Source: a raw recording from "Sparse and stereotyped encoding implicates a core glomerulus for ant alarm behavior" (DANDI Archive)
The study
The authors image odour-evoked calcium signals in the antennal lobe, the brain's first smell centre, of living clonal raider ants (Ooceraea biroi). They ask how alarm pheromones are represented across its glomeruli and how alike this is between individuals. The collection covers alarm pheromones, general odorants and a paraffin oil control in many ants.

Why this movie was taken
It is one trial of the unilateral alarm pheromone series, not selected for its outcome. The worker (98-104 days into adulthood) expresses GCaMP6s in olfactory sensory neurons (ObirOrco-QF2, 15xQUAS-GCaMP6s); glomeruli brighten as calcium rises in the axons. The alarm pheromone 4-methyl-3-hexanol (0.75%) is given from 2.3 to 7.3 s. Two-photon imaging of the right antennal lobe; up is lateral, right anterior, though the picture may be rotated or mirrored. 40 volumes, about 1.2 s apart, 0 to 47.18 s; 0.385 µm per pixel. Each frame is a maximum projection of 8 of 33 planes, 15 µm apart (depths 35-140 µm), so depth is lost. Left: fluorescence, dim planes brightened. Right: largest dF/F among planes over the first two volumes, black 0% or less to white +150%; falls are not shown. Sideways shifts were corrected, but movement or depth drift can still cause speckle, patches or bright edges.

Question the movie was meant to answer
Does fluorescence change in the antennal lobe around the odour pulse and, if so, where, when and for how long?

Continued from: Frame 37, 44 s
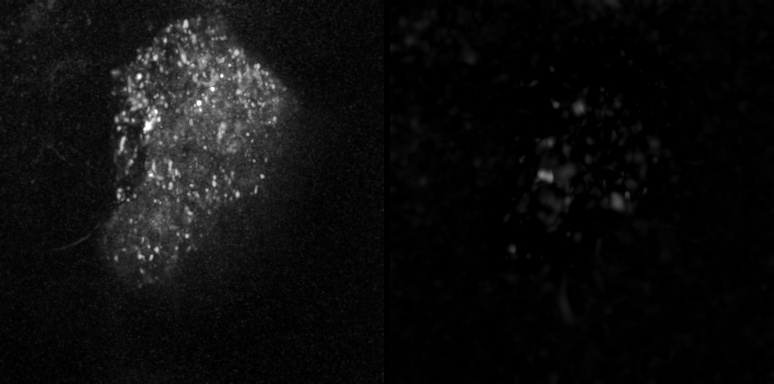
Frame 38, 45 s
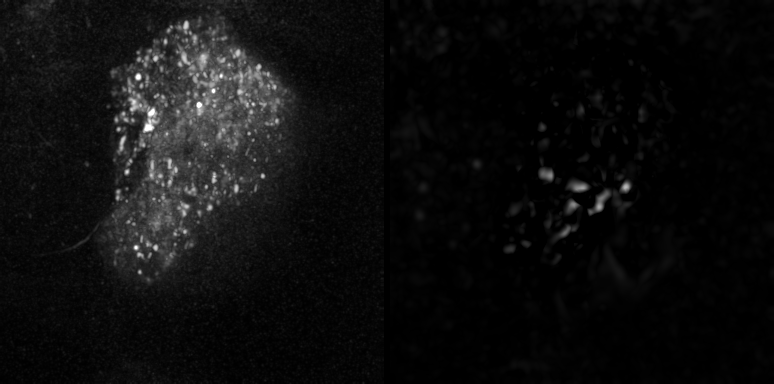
The antennal lobe has probably jumped back to the displaced position seen at 4, 7, 13, 17 and 25 s, now about 38 s after 4-methyl-3-hexanol ended. The medial band returns within one volume as angular bars around dark gaps, with the compact spot at its anterior end. The V-shaped streak outside the neuropil reappears, and the neighbouring fibre lengthens in the resting fluorescence. Such a late recurrence further weakens any claim that the 4 s band was sensory input, although it cannot exclude a small response hidden beneath it.

The smoother patches of 44 s are mostly gone, including the rounded anterior one, which leaves at most a faint remnant beside the new bars. Calcium in strongly active terminals should usually have left clearer copies, so those patches were probably a passing depth position.

The two-lobed central posterior patch keeps its place and much of its brightness through the jump. Spontaneous input to one glomerulus remains possible, but a stably offset grain is likelier.

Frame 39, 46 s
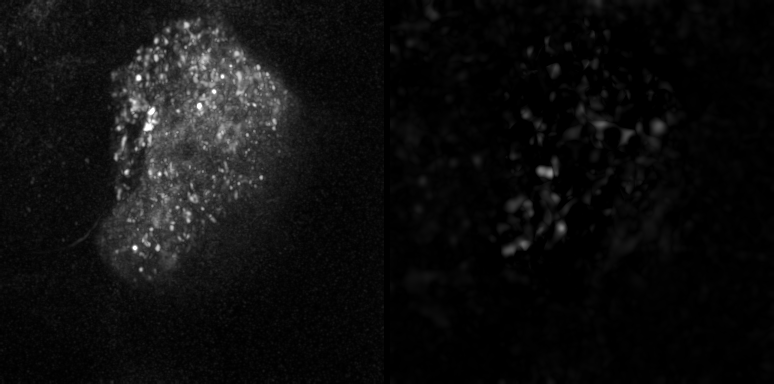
The antennal lobe has probably slipped out of its displaced position again, about 39 s after 4-methyl-3-hexanol ended. The medial band's strong bars vanish within one volume, with a compact, rounder spot left near one posterior bar. Sensory terminals holding enough calcium to produce those bars should usually leave dimmer copies. The outside V-shaped streak smears into a diffuse haze, the neighbouring fibre shortens and the grains regroup, as at earlier exits.

A rounded patch now appears near the anterior margin, beside angular wedges around a dark gap. Alone it could pass for a glomerulus, but arising with this shift makes new tissue in the sampled planes likelier than spontaneous firing.

Several small patches at the posterior medial end, and the two-lobed central posterior patch, stay in place and brighten slightly. Their persistence fits stably offset grains; continued local calcium is possible. The central site was also bright around the pulse, but its present episode began some 20 s after the odour and cannot be credited to it.

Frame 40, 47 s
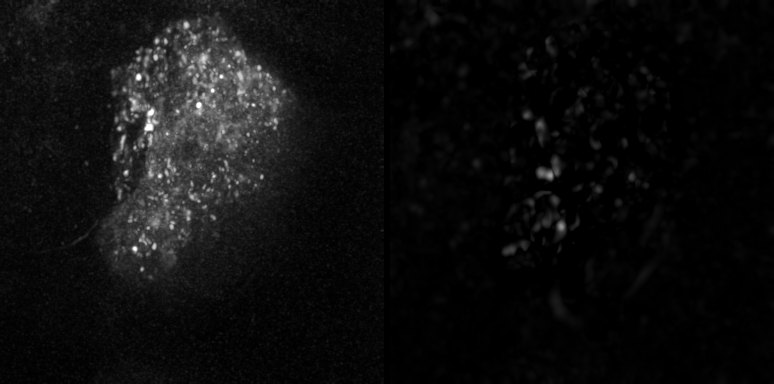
The antennal lobe has probably shifted again rather than received new sensory input, about 40 s after 4-methyl-3-hexanol ended. The rounded anterior patch and its wedges vanish within one volume, without the dimmer copies expected from strongly active terminals, so they were probably passing tissue. The neighbouring fibre lengthens and two streaks sharpen outside the neuropil, yet the medial band does not rebuild. These signs therefore mark movement in general, not one exact position as I had implied.

A ring of curved fragments forms around the posterior medial patches. It could outline a glomerulus, but its interior is patchy, as expected from shifted edges. An elongated patch also returns over the brightest grain cluster, which has separated slightly.

The two-lobed central posterior patch ends the trial still in place, without lasting decay, probably an offset grain by now. The lateral posterior patch remains at baseline, so its single rise at 7 s and fade by 29 s stands as the best candidate for an odour-locked response. It is small and untested by repeats, and movement could conceal others.

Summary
Olfactory sensory neurons carry antennal odour signals into antennal lobe glomeruli. When an odorant opens receptor-Orco channels, the neurons spike, calcium enters their terminals and GCaMP6s brightens. At 0 s the resting lobe is filled with labelled axons and bright grains, with almost no dF/F. Two changes then overlap. A broken medial band flares at 4 and 7 s and recurs at 13, 17, 25, 34 and 45 s, as bars around dark gaps, usually while a neighbouring fibre shifts and V-shaped streaks appear outside the neuropil. Other patterns come between, including widespread speckle at 11 and 21 s. The lobe was therefore probably moving repeatedly between several positions and depths. Beneath this movement, two small posterior patches begin near the end of 4-methyl-3-hexanol delivery (2.3-7.3 s) and hold their places. The lateral one starts at 7 s, is brightest by 8-13 s and fades to near baseline by 29 s. The central one starts at 6 s, peaks at 10 s and fades by 22 s, then returns at the same spot from 28 to 47 s. Most of the lobe shows no sustained rise in sensory calcium.

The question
Probably yes, but only in one or two small places. The best candidate is the lateral posterior patch, about 7 µm across: up roughly 40%, half-faded by about 19-25 s, gone by 29 s. It is absent when the lobe is displaced at 4 s, present in that same position at 7, 13, 17 and 25 s, and absent again at 34 and 45 s, so this recurring movement does not explain it. Its delay and slow decay match responding glomeruli in other ants of this study, which began at about 5-8.5 s, peaked at 8.5-13 s and took about 7-20 s to halve; one ant given 48% 4-methyl-3-hexanol brightened at a similar lateral posterior site, although whether it is the same glomerulus is unknown. The central patch's first episode, up roughly 55%, fits too, but its return without odour makes it less certain. Few responding glomeruli would agree with the sparse alarm coding known in this species (PMC11265976). The medial band should not be read as a response. A slow local depth change is not excluded, and other small responses may be hidden by movement.

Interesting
1. The lobe returns irregularly to similar displaced positions (4, 7, 13, 17, 25, 34, 45 s). Muscle or gut contractions may pull on the brain; I am fairly confident of movement, but not of its source. Imaging a calcium-independent marker alongside head muscles, with and without odour, would test this.

2. The lateral posterior patch rises and fades once, while the central one brightens twice at the same spot. The first may be a glomerulus responding to the pheromone (moderate confidence); the second may combine a response with a shifted grain or later spontaneous firing (low confidence). Repeat trials, paraffin oil controls and single-plane tracking with a reference dye would separate these.

3. Bright grains stud the resting neuropil, densest near the posterior margin. They could be axon swellings, accumulated indicator or autofluorescent deposits, perhaps related to this worker's age (a guess). Imaging unlabelled and younger ants, and staining for GCaMP and synaptic proteins, would tell.

